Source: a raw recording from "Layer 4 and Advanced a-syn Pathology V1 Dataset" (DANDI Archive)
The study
Alpha-synuclein preformed fibrils, which seed Lewy-like aggregates, were injected into mouse primary visual cortex (V1), and neuronal calcium was imaged there in vivo months later. The collection covers layer 4 (Scnn1a-Cre:GCaMP8s mice, 3-6 months) and an advanced stage (Thy1-jRGECO1a mice, 11-13 months), in spontaneous and visual stimulation runs.

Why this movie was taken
It is one spontaneous run of many, from live Thy1-jRGECO1a mouse 1258, 12 months after injection; whether it got fibrils or was a control is not stated. Two-photon imaging of jRGECO1a, a red calcium indicator in excitatory neurons that brightens when they fire; it does not label aggregates. Left: fluorescence, fixed contrast. Right: dF/F above each pixel's 30th percentile in this clip, black 0% to white +27%; fine speckle is noise, embossed edges are tissue motion. Excerpt of raw frames 1326-1925 of 3000, taken at 10 Hz, 4 averaged per frame (0.4 s), 150 frames, 0-59.6 s of clip time. Rigidly aligned (shifts up to 2 px) and smoothed in space and time; brief events are blurred. Bleaching uncorrected; scale and depth not given; the view may be rotated or mirrored. No stimulus is described. Not chosen for content; may be uneventful.

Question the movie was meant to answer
What spontaneous calcium activity, if any, occurs in this V1 field, where and when, and how does it differ from noise or tissue motion?

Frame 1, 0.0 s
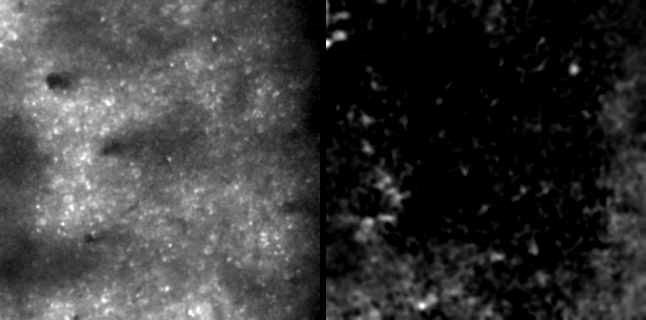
This is living mouse visual cortex, where excitatory neurons carry jRGECO1a in their cell bodies, dendrites and axons. When a neuron fires, calcium enters through voltage-gated channels, binds the indicator and brightens it; pumps and buffers then clear the calcium over some hundreds of milliseconds. With no stimulus described, any activity should come from ongoing recurrent, thalamic and arousal-related input. Alpha-synuclein seeding could alter that activity, but this animal's treatment is unknown and aggregates are unlabelled.

The tissue here is mostly finely grained neuropil, a mesh of processes, with scattered small round or ring-shaped profiles that are probably cell bodies with dimmer nuclei. The smaller bright puncta may be dendrites or boutons in cross-section, but jRGECO1a is also known to accumulate in lysosomes, including in Thy1-jRGECO1a lines (PMC4846379, PMC6181368), and ageing neurons store autofluorescent lipofuscin, so a steady spot need not be an active one. The small dark holes and broad dim bands are probably blood vessels and their shadows.

Most of the central neuropil sits near its own baseline. Calcium signal may be modestly raised in diffuse neuropil along two margins and in a few compact spots, one isolated toward the upper far side. The streaked patches beside bright puncta could equally be tissue displacement, and one frame cannot separate these from transients.

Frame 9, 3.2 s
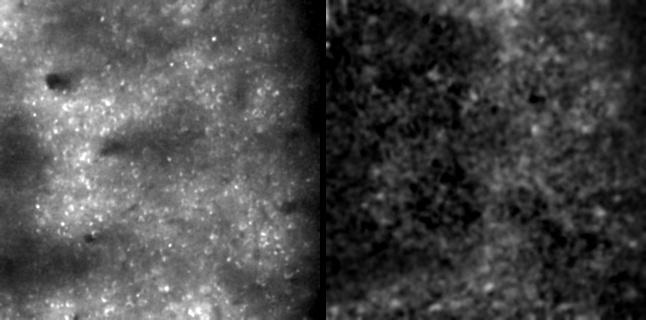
The neuropil goes through a field-wide trough and then a shared rise, possibly a lull followed by a burst of synchronous input to many dendrites and axons. The margin signal and the isolated spot fade by 0.4 s, and by 1.2-1.6 s the whole field lies well below its baseline, by about 14% in the neuropil at 1.2 s. Signal returns as scattered patches at 2.0 s and is widespread, though uneven, by 2.4-2.8 s. Slow cortical population fluctuations behave this way in quiet or drowsy mice, but arousal was not measured here.

The swing is probably not local calcium alone. The lumen of the upper vessel hole, which should hold no indicator, and the dim far margin fall by about as much as the neuropil, so out-of-focus light, blood absorbing the fluorescence or another field-wide change must contribute; in mouse cortex, blood changes alone can mimic indicator signals under two-photon imaging (PMC12119086). Bright puncta fall less, by about 9%, which a plain loss of brightness would not produce. They keep their pattern, so sideways motion cannot explain the swing either.

Compact spots ride on the rise: one in the upper field is bright at 2.4-2.8 s and largely gone at 3.2 s, when fainter ones stand out elsewhere. They are probably brief transients in single cells or processes.

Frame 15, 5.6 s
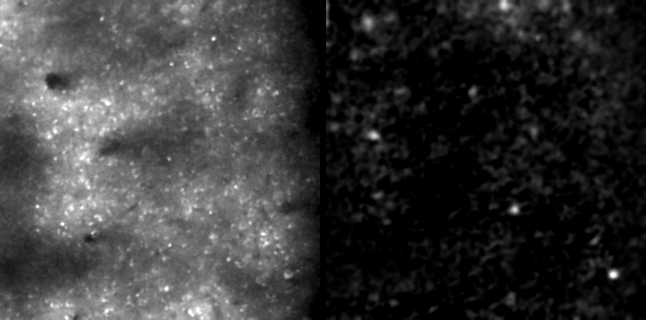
The shared neuropil rise peaks near 3.6 s, starts to fade by 4.0 s and is largely gone by 4.8 s, so the whole swell lasts about two seconds. This fits a brief spell of synchronous input followed by calcium clearance. The dim far margin brightens and fades by a similar fraction, so a field-wide change in light could still contribute.

Individual compact structures follow their own timing. One toward the lower far side is bright at 3.6-4.0 s and nearly gone by 4.4 s. A neighbour nearer that corner then brightens and stays high through 5.6 s, while the field around it is at baseline. Another spot, on the opposite side, outlasts the swell until about 5.2 s, and a new one appears in the lower central field at 5.6 s. Such staggered, local rises in a dimming field are hard to attribute to shared motion, so they are probably activity in separate small cells or their processes. The second-long plateau suggests repeated spiking rather than a single spike, though smoothing lengthens it.

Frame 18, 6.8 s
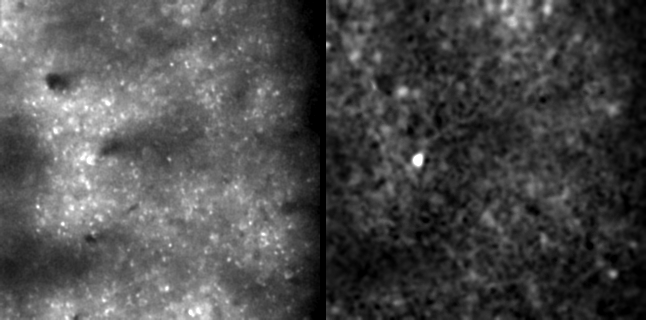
One compact structure beside the tip of the central vessel shadow now has the strongest calcium signal in the field. It is faint at 6.0 s, while the surrounding neuropil is in a trough, and exceeds the +27% display limit at 6.4 and 6.8 s. It also brightens visibly in the raw fluorescence while its neighbours do not, so this is probably a real calcium influx, perhaps from a burst of spikes in one neuron. A dendrite cut across or a small cell profile would fit, but without a scale I cannot say which.

The spots active at 5.6 s decline separately: the two nearer the centre fade by 6.4 s, and the one near the lower far corner, high for about two seconds, falls only by 6.8 s.

The neuropil then rises again at 6.4-6.8 s, after the local event began, suggesting renewed shared input. A dark patch with a bright rim at the upper vessel hole at 6.8 s suggests slight tissue movement, which may add to this diffuse rise.

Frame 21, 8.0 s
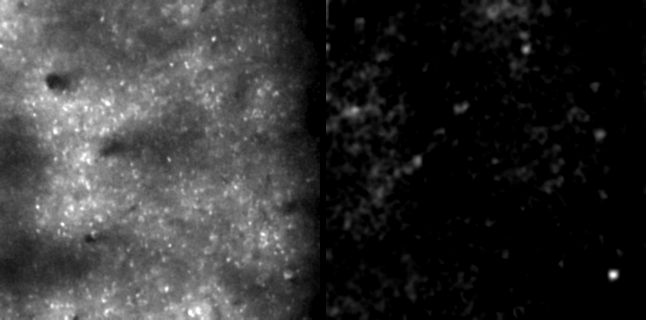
The shared neuropil rise collapses between 7.2 and 8.0 s, leaving weak signal mainly along the margin opposite the dim one and in an upper patch. This probably combines the end of synchronous input with calcium clearance. Tissue displacement may add to it: at 7.2 s nearly a quarter of the bright puncta lag behind their surroundings, and they rejoin them by 8.0 s as the signal falls.

The structure beside the vessel tip winds down from 6.8 s, losing most of its signal by 7.6 s and leaving a faint remnant at 8.0 s. In V1 cells of Thy1-jRGECO1a mice the signal halves in roughly 0.1-0.2 s after a response (PMC6181368), so a fall lasting about a second suggests that firing tapers off rather than stopping at once, although smoothing also stretches it. The faint line leading from it could be its dendrite, but it follows the vessel shadow's edge, so displacement is equally possible.

The structure near the lower far corner, dimmer at 6.8-7.2 s, brightens again at 7.6 s and stays bright as the surrounding field darkens. It is therefore probably active repeatedly, with timing separate from the shared swell.

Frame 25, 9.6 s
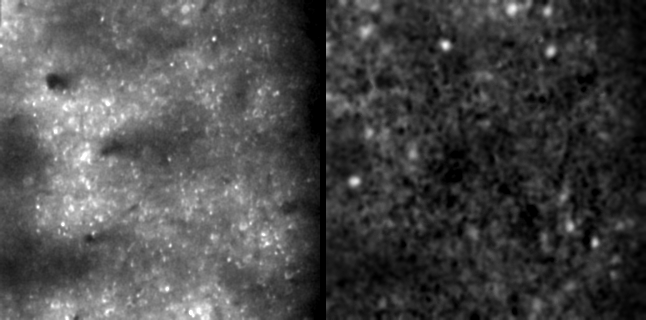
The neuropil passes through another deep lull and then starts another shared rise, probably a pause in synchronous input followed by its return. Nearly the whole field is below baseline at 8.4-8.8 s, by about 4%, shallower than the trough near 1.2 s; signal returns in patches at 9.2 s, and by 9.6 s it is raised almost everywhere, less so around the central vessel shadow. The vessel hole and dim far margin move the same way, so part of this swing may be field-wide light rather than calcium. A small wedge that persists at the upper vessel hole during the lull suggests slight tissue displacement as well.

Several compact structures join the rise. One at the upper margin leads, detectable at 8.8 s while the field is still low. Others in the upper field and near the near-side margin are faint at 9.2 s and bright by 9.6 s. They stand well above their surroundings, so they are probably local calcium influxes recruited by the same input. The lower far-corner structure, by contrast, fades by 8.4 s and stays quiet.

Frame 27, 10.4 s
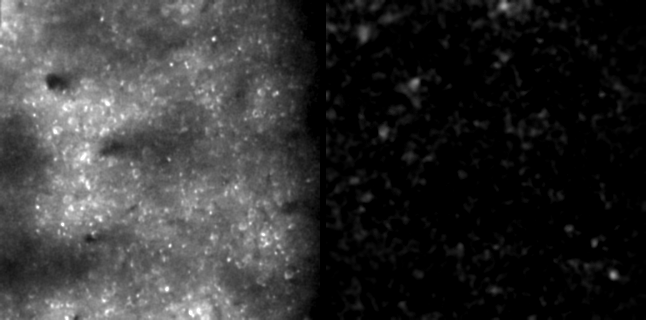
The shared neuropil rise ends quickly: it is already weak at 10.0 s and almost gone at 10.4 s, probably as synchronous input stops and calcium clears. Swells have now peaked near 3.6, 6.8 and 9.6 s, about three seconds apart, compatible with slow population fluctuation, though three peaks do not establish a rhythm. Bright puncta keep most of their signal through this fall, which argues against a simple loss of brightness.

The compact structures that joined the rise decay at different rates. One in the upper far field is nearly gone by 10.0 s, while another nearer the centre and the one by the near-side margin last until then and largely vanish by 10.4 s. This fits brief, separate calcium transients.

Against the falling background, a structure in the lower far corner strengthens from 10.0 to 10.4 s, so it is probably active independently. A patch beside the upper vessel hole first becomes clear at 10.4 s; because tissue there has seemed to shift before, displacement remains possible.

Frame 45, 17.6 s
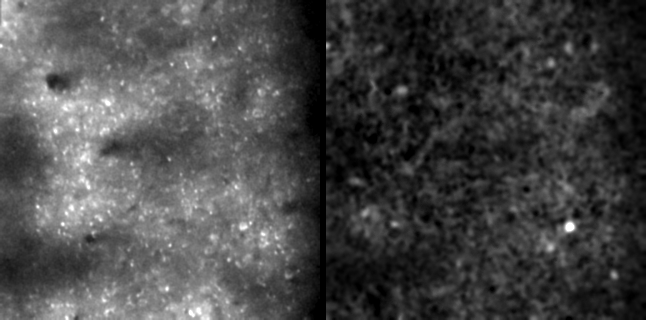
Sparse, separate activity now dominates, with compact structures taking turns while the shared neuropil signal rises only modestly near 12.0 and 14.0 s. The patch beside the upper vessel hole becomes a compact structure about 25% above its surroundings at 10.8-11.2 s and fades by 12.4 s, so it is probably an active cell rather than displacement. A pair toward the lower far corner is active at 11.6-12.8 s; the inner one is quiet by 14.0 s, and the corner one fades by 15.2 s but brightens again near 16.0 s. A structure at the lower margin then exceeds the display limit almost without a break from 13.6 to 16.0 s, fading by 16.4 s as calcium is probably cleared after sustained or repeated spiking.

The clearest repetition is in a structure just inside that pair: moderate at 11.6 s, bright at 15.2 s, absent at 16.4 s and saturated at 17.6 s, in the same place as the event at 3.6-4.0 s. Its raw fluorescence rises while neighbouring puncta keep their places, so this is probably repeated calcium influx in one small cell.

Neuropil signal returns broadly at 17.6 s. The streak along the vessel shadow could be a dendrite, but slight displacement or a vessel diameter change fits too. These uneven rises weaken the idea of a three-second rhythm.

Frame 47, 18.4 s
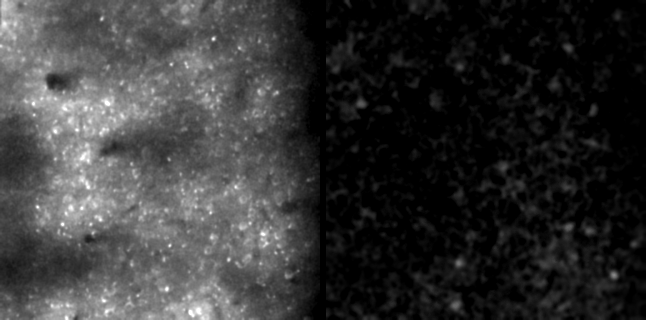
The shared neuropil rise ends abruptly: it persists with modest weakening at 18.0 s, then falls to or near baseline across most of the field by 18.4 s, leaving weak signal mainly in the lower far half. The strongly active structure there falls with it, still very bright at 18.0 s but only a faint remnant, in the same place, at 18.4 s. Its punctum also dims in raw fluorescence, so calcium is probably being cleared after a spike burst. That is a steeper fall than the structure beside the vessel tip showed, but still within what jRGECO1a allows once firing stops, since its signal halves in 0.1-0.2 s in V1 cells of such mice (PMC6181368). The surrounding puncta stay sharp and in place, so axial movement is not needed to explain it.

Other compact structures do not follow the collapse. The one nearest the lower far corner stays active, and two near the lower margin, first evident at 18.0 s, persist. An upper far spot instead peaks at 18.0 s and then fades. These separate timings again suggest local calcium influxes. The streak along the vessel shadow is gone by 18.0 s, which does not resolve its origin.

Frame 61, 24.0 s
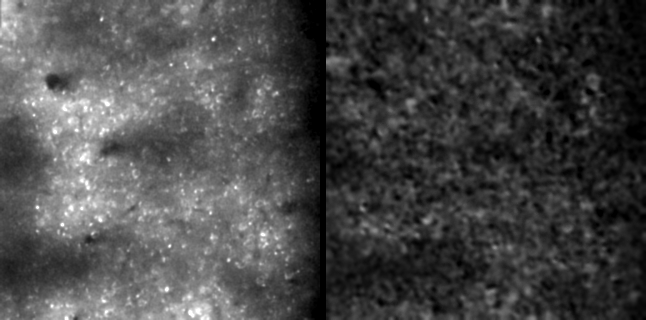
The neuropil goes through another swell, a deep lull and a broad return, probably as shared synaptic input strengthens, lapses and resumes. Signal rises in two pulses, near 19.6 and 20.8 s, the second stronger toward the upper field. By 21.2 s it has fallen unevenly, and at 21.6-22.0 s most of the field is at or below baseline. It partly recovers at 23.2 s, then is raised almost everywhere at 24.0 s.

Compact structures keep changing membership. One below and beyond the central vessel shadow, where the spot of 5.6 s had appeared, is bright at 19.2-19.6 s and gone by 20.4 s, when others are active near the vessel tip and in the upper field. Two upper far spots stand out at 22.0 s, and the far-corner structure reappears in its previous place. As the lull ends, one structure toward the far margin and another near the lower margin peak at 22.8-23.2 s. Activity during this lull again favours local calcium influx over field-wide brightness change.

The 24.0 s rise recruits few distinct structures, and a streaky texture at 23.6-24.0 s suggests quick tissue movement. However, bright puncta keep their places and rise with the neuropil, so displacement is unlikely to explain the whole rise; a field-wide change in light still could.

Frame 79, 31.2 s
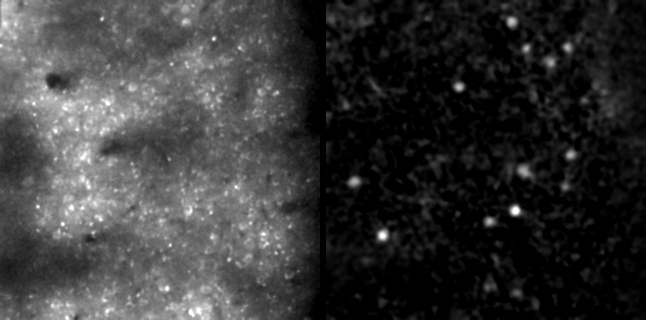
Local activity separates from the shared neuropil signal: by 31.2 s about ten compact structures are active while the neuropil is back near baseline. The swell under way at 24.0 s peaks at 24.4 s, about 8% above baseline, and a second follows at 26.8 s; diffuse signal then weakens unevenly, with a partial return at 30.4 s. At 24.4 s puncta keep their sharpness and places, so displacement does not explain that peak. Weaker synchronous input or a field-wide change could each explain the later loss, but neither easily produces these discrete rises.

A structure in the lower central field, at the site already active at 5.6 and 19.2 s, is bright at 25.2 s, undetectable at 26.4 s, saturated at 27.6 s, weaker at 28.8 s, saturated again at 30.0 s and still bright at 31.2 s. It stays in one place, rises nearly 60% above its surroundings and brightens in raw fluorescence, so it probably fires repeated bursts, with calcium falling between them. A structure nearer the near-side margin, level with the vessel tip, is active at 28.8-30.0 s, and another below it at 29.2-31.2 s, as upper-field cells and then an upper-far group emerge.

Many active structures look round or ring-like in raw fluorescence and are similar in width, which suggests small cell bodies with dim nuclei. The streak by the upper vessel hole remains probable displacement.

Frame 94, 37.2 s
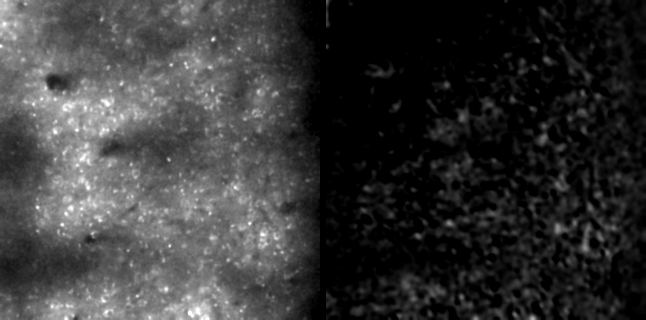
The local activity ends together with the shared neuropil signal, and both return only partly, probably because a spell of firing gives way to a pause in network drive. By 32.0 s most of the roughly ten active structures have left faint remnants or vanished, and by 33.2 s almost the whole field is below baseline, with no clear compact transient. The two brightest structures, one in the lower central field and one toward the lower near side, disappear before several weaker ones. A uniform brightness loss should have spared them longest, so their own calcium probably fell, although axial movement could have deepened the field-wide drop.

Diffuse signal returns first in the lower far half at 34.4 s and covers the field at 35.2 s, accompanied by a few different compact structures. It collapses by 36.0 s, while an upper-field spot is still fading. The weak rise at 37.2 s lacks distinct active cells, and streaks near the upper vessel hole suggest that displacement contributes.

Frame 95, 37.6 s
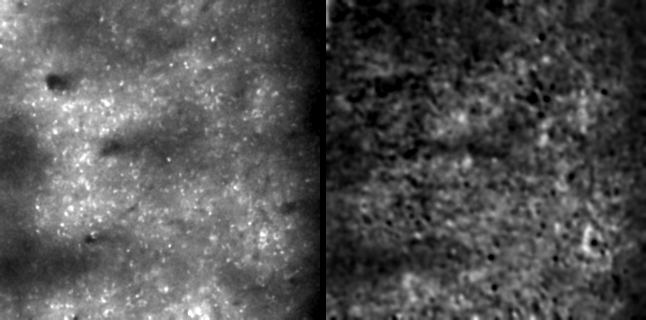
The neuropil signal rises across almost the whole field within 0.4 s, from near baseline to about 9% above it, so the weak rise at 37.2 s now looks like the start of another swell, probably shared synaptic input returning to many dendrites and axons. The tissue over the central vessel shadow rises least.

This rise also carries clear signs of displacement. Most bright puncta brighten, but about a quarter lag well behind the neuropil around them and appear as dark points, far more than during sharp, well-registered swells such as that of 24.4 s. Fine structure also matches its usual pattern less well here, so the tissue has probably shifted slightly, perhaps in depth, and the lagging points cannot be taken as lysosomal indicator or lipofuscin on this evidence.

A few compact structures, faint at 37.2 s, strengthen in place with the field, so they are weak evidence for separate firing. The strongest, an elongated structure toward the lower far side, could be an active dendrite, but the dark point directly beside it suggests that displacement contributes. No saturated, independent transient appears.

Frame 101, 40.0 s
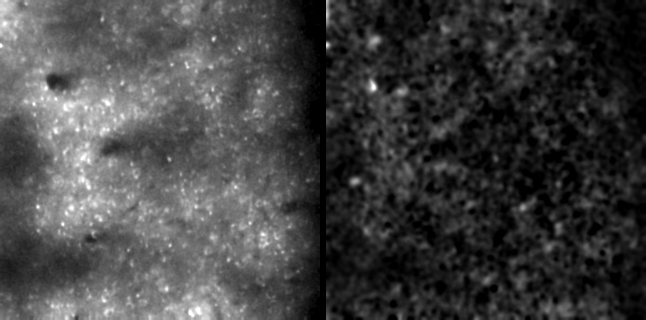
Individual neurons or their processes fire in succession while the shared neuropil drive first holds and then wanes. Diffuse signal peaks at 38.0 s, about 11% above baseline, stays close to that through 39.2 s, and has only halved by 40.0 s, when most of the field is still above baseline. A pair toward the upper far side is active at 38.0-38.4 s, its stronger member more than 40% above its surroundings. A structure below the upper vessel hole follows at 38.8-39.2 s, brightening in raw fluorescence too, and fades through 39.6 s.

Three structures in a rough row across the lower half peak near 39.2 s. The middle one is a double spot with a thin tapering extension, and all its parts fade in place, leaving a remnant at 40.0 s. One half of it lies where the lower central cell burst at 25.2-31.2 s, so calcium is probably entering that cell again together with its process or a close neighbour.

The elongated structure from 37.6 s vanishes by 38.4 s. The dark points, in contrast, stay common through 39.2 s and decline only as the neuropil signal does, so tissue displacement probably accompanies the whole swell and may inflate it. The wedge at the vessel hole at 40.0 s remains motion-suspect.

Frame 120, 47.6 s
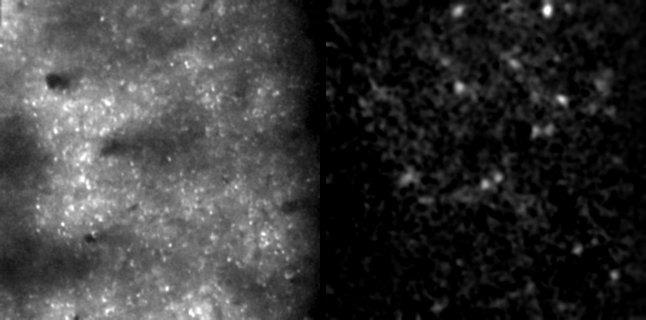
The neurons shift from shared to sparse, separate activity. Diffuse neuropil signal dips at 40.8 s, swells again at 41.6 s, becomes patchy by 42.4 s and is lowest at 43.2-43.6 s, when nearly nine-tenths of the field is at or below baseline, probably as synchronous input lapses. It then hovers near baseline until about 46.0 s.

Two structures toward the near-side margin exceed the display limit at 41.6-42.0 s, each about 40% above its surroundings at peak, and fade by 43.2 s; the lower one lies where the near-side spots of 9.6 and 31.2 s appeared. The corner structure follows, saturating at 43.2 s in the depth of the lull. Two toward the lower far side are bright at 44.0 s, one very strongly, and a third beside them and a close pair in the near half have joined by 45.2 s. Local calcium influx explains such staggered rises better than a field-wide change.

A pair below and beyond the central vessel shadow is active at 42.4-42.8 s, undetectable from 43.6 s, faint at 46.4 s and bright again at 46.8-47.6 s in the same places, riding a small neuropil rise near 47 s. It could be two compartments of one neuron or neighbours sharing input. By 47.6 s that rise is fading, and about ten structures are active, mostly in the upper field. The streak at the upper vessel hole remains motion-suspect.

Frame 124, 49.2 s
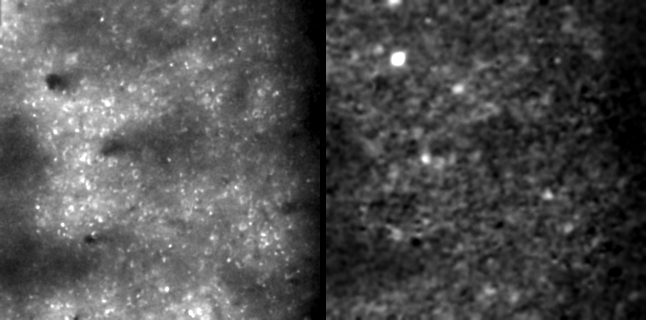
The neurons return to shared activity, and one of them joins with a strong event of its own. Neuropil signal spreads and strengthens over 1.6 s until it is raised by about 9% across most of the field, probably as synchronous input builds. Bright puncta and the vessel hole rise by a similar fraction, so a change in light across the field may contribute; a few curved rims by the vessel holes suggest local displacement, but most of the tissue keeps its pattern.

A structure above and beyond the upper vessel hole is undetectable at 48.0 s, bright at 48.4 s and saturated at 48.8-49.2 s, about 50% above its surroundings. It is round, as wide as the other active cell profiles, and only faintly visible in raw fluorescence, so it is probably a dim cell body firing a sustained burst. Nothing similar happens around it, which argues against motion.

Most earlier spots fade as the field brightens. The pair beyond the central vessel shadow separates: one member is nearly lost by 48.0 s, the other lingers until 48.4 s, which slightly favours two neighbours. An upper-field spot dims at 48.4-48.8 s and recovers at 49.2 s, while another emerges beside the vessel tip, so membership keeps changing.

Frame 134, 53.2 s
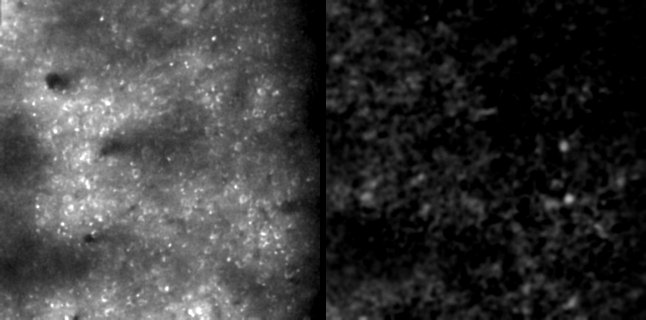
The neurons pass activity between small, changing groups while the shared drive peaks, lingers and then lapses. Neuropil signal reaches its height at 49.6 s, about 10% above baseline, dips at 51.2 s, recovers partly at 52.0 s and is close to baseline by 53.2 s. The vessel hole and puncta follow the first peak closely, so part of it may be a field-wide change in light.

The bursting cell body beyond the upper vessel hole loses most of its signal by 50.0 s and leaves only a faint trace at 50.4 s. This decay while the surrounding neuropil is still raised fits calcium clearance after a burst, rather than lost focus. A neighbour above and beyond it is bright at 50.0-50.4 s and gone by 51.2 s, while the upper-field spot holds until 50.8 s before fading. As diffuse signal dips at 51.2 s, a largely different set appears, and membership changes again by 52.0 s, when the lower central site of 25.2-31.2 s brightens once more. The strongest structure at 52.0-52.4 s, elongated and toward the upper far side, is probably active, but bright and dark streaks beside it suggest some displacement.

At 53.2 s about a quarter of the field is at or below baseline, mostly in the upper far half. One lower far structure persists and another appears above it, favouring local calcium influx.

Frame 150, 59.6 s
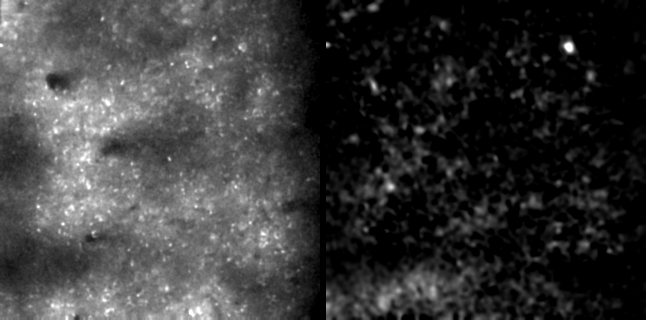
The neurons' shared drive lapses further, yet one cell fires strongly on its own. Neuropil signal is below baseline at 54.0-54.4 s, returns weakly at 55.2 s and is almost absent at 56.4 s. Around that moment, from 56.0 to 56.8 s, a round profile beyond the upper vessel hole, roughly level with it, exceeds the display limit, rises about 60% above its surroundings and brightens plainly in raw fluorescence. It lies where the upper-field spots of 30.0-31.6 and 49.2-50.8 s appeared, so it is probably one small cell body loading with calcium in another spike burst; it is hardly visible at 55.2 s and lost again by 57.6 s.

The broad rise at 57.6-58.4 s is weaker evidence for synchronous input. Dark points and rims appear with it, fine structure departs from its usual pattern, and several ring-like cells have lost their outlines by 59.6 s, so the tissue probably shifted axially. The lingering signal along the lower near margin may share that cause. Two compact structures in the upper near corner saturate at 58.4-59.2 s, one after the other; they may be active cells, though this shift makes that less certain.

As the neuropil dims unevenly at 59.6 s, a compact upper-far structure saturates and brightens in raw fluorescence, where a weaker event had occurred at 31.2-31.6 s. It is probably active again, though a cell moving into focus remains possible.

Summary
Excitatory neurons in this visual cortex fired brief, separate events of their own, against a shared neuropil signal that rose and fell across the field. Spikes admit calcium, which brightens jRGECO1a, and pumps and buffers then clear it; recurrent and thalamic input probably supplies the drive.

Diffuse neuropil signal swelled by about 4-11%, near 3.6, 6.8, 9.6, 17.6, 20.8, 24.4, 26.8, 38.0, 41.6 and 49.6 s among others, commonly two to four seconds apart but with no steady rhythm. Between swells it fell below baseline, most deeply near 1.2 s (about 14%), 32.8 s (7%), 36.8 s and 8.4-8.8 s (4-5%).

Compact structures, probably small cell bodies with dim nuclei, kept their own timing. One beside the vessel tip peaked at 6.4-6.8 s and decayed over about a second, while one near the lower far corner stayed bright at 8.0 s as the field darkened. A lower-margin cell stayed saturated from 13.6 to 16.0 s. A lower central cell saturated at 27.6 and 30.0 s, about ten structures were active at 31.2 s, and all clear transients had stopped by 33.2 s. Cells in the upper field burst at 48.8-49.2 and 56.4 s, and an upper-far structure brightened at 59.6 s.

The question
This movie answers the question partly. Local spontaneous activity is well supported: compact structures brighten in fixed places, in raw fluorescence as well as dF/F, while neighbours stay steady, and most events last about one to three seconds. About 80 places rose by more than 16% over their surroundings at some moment, while only one fell by as much; noise would be more balanced, although motion explains a few rises. The best frames are 6.4-8.0, 13.6-17.6, 27.6-31.2, 41.6-44.0, 48.4-50.4 and 56.4 s. The sites are spread across the field, with fewest in its lower third. Noise speckle is fainter and does not persist in place; motion gives paired bright and dark edges, as around the vessel holes.

The field-wide swells remain ambiguous. The vessel hole, which should hold no indicator, and the dim far margin rise and fall by about the same fraction as the neuropil, so out-of-focus light, blood absorption (PMC12119086) or a brightness change must contribute. Bright puncta swing only about two-thirds as much, so a plain brightness change is not the whole story. Tissue displacement clearly accompanies the swells at 37.2-39.2 and 57.6-59.2 s, but not that at 24.4 s. Spike counts, cell identity and any effect of fibrils cannot be determined.

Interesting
1. Some structures fired during neuropil lulls (8.0, 22.0, 31.6, 43.2 and 56.4 s). These neurons may be only weakly coupled to the population, like the "soloists" described in other cortex (PMC13171287), or driven by inputs that the neuropil average hides. I am fairly confident of the separate timing, not of the cause. Motion-corrected traces from the full run, correlated with local neuropil and with pupil or running records, would test this.

2. A few sites were active repeatedly. The lower central cell fired at 5.6, 19.2, 25.2, 27.2-31.2, 39.2 and 52.4 s, and an upper-field cell at 30.0-31.6, 49.2-50.8 and 56.4 s, while just over half of the sites fired only once. This could reflect intrinsic bursting, strong recurrent input or hyperexcitability. Nine months after fibrils were injected into the striatum, layer 2/3 neurons of mouse somatosensory cortex were spontaneously more active (PMC8643497), but pathology is only a guess here. I am confident of the repetition. Event rates across all runs, compared blind between fibril and control mice with aggregates stained afterwards, would test it.

3. Bright puncta followed the swings at only about two-thirds of the neuropil's size, and at about half to four-fifths in three other spontaneous recordings of this dataset, including one from the same mouse. They could hold lysosomal indicator, which responds less than the cell around it (PMC4846379), or lipofuscin, mixed with light from responding neuropil. My confidence in the ratio is moderate and in the cause low. Spectral or lifetime imaging, lysosomal staining, a calcium-independent label and a z-stack to measure axial shift would separate these.

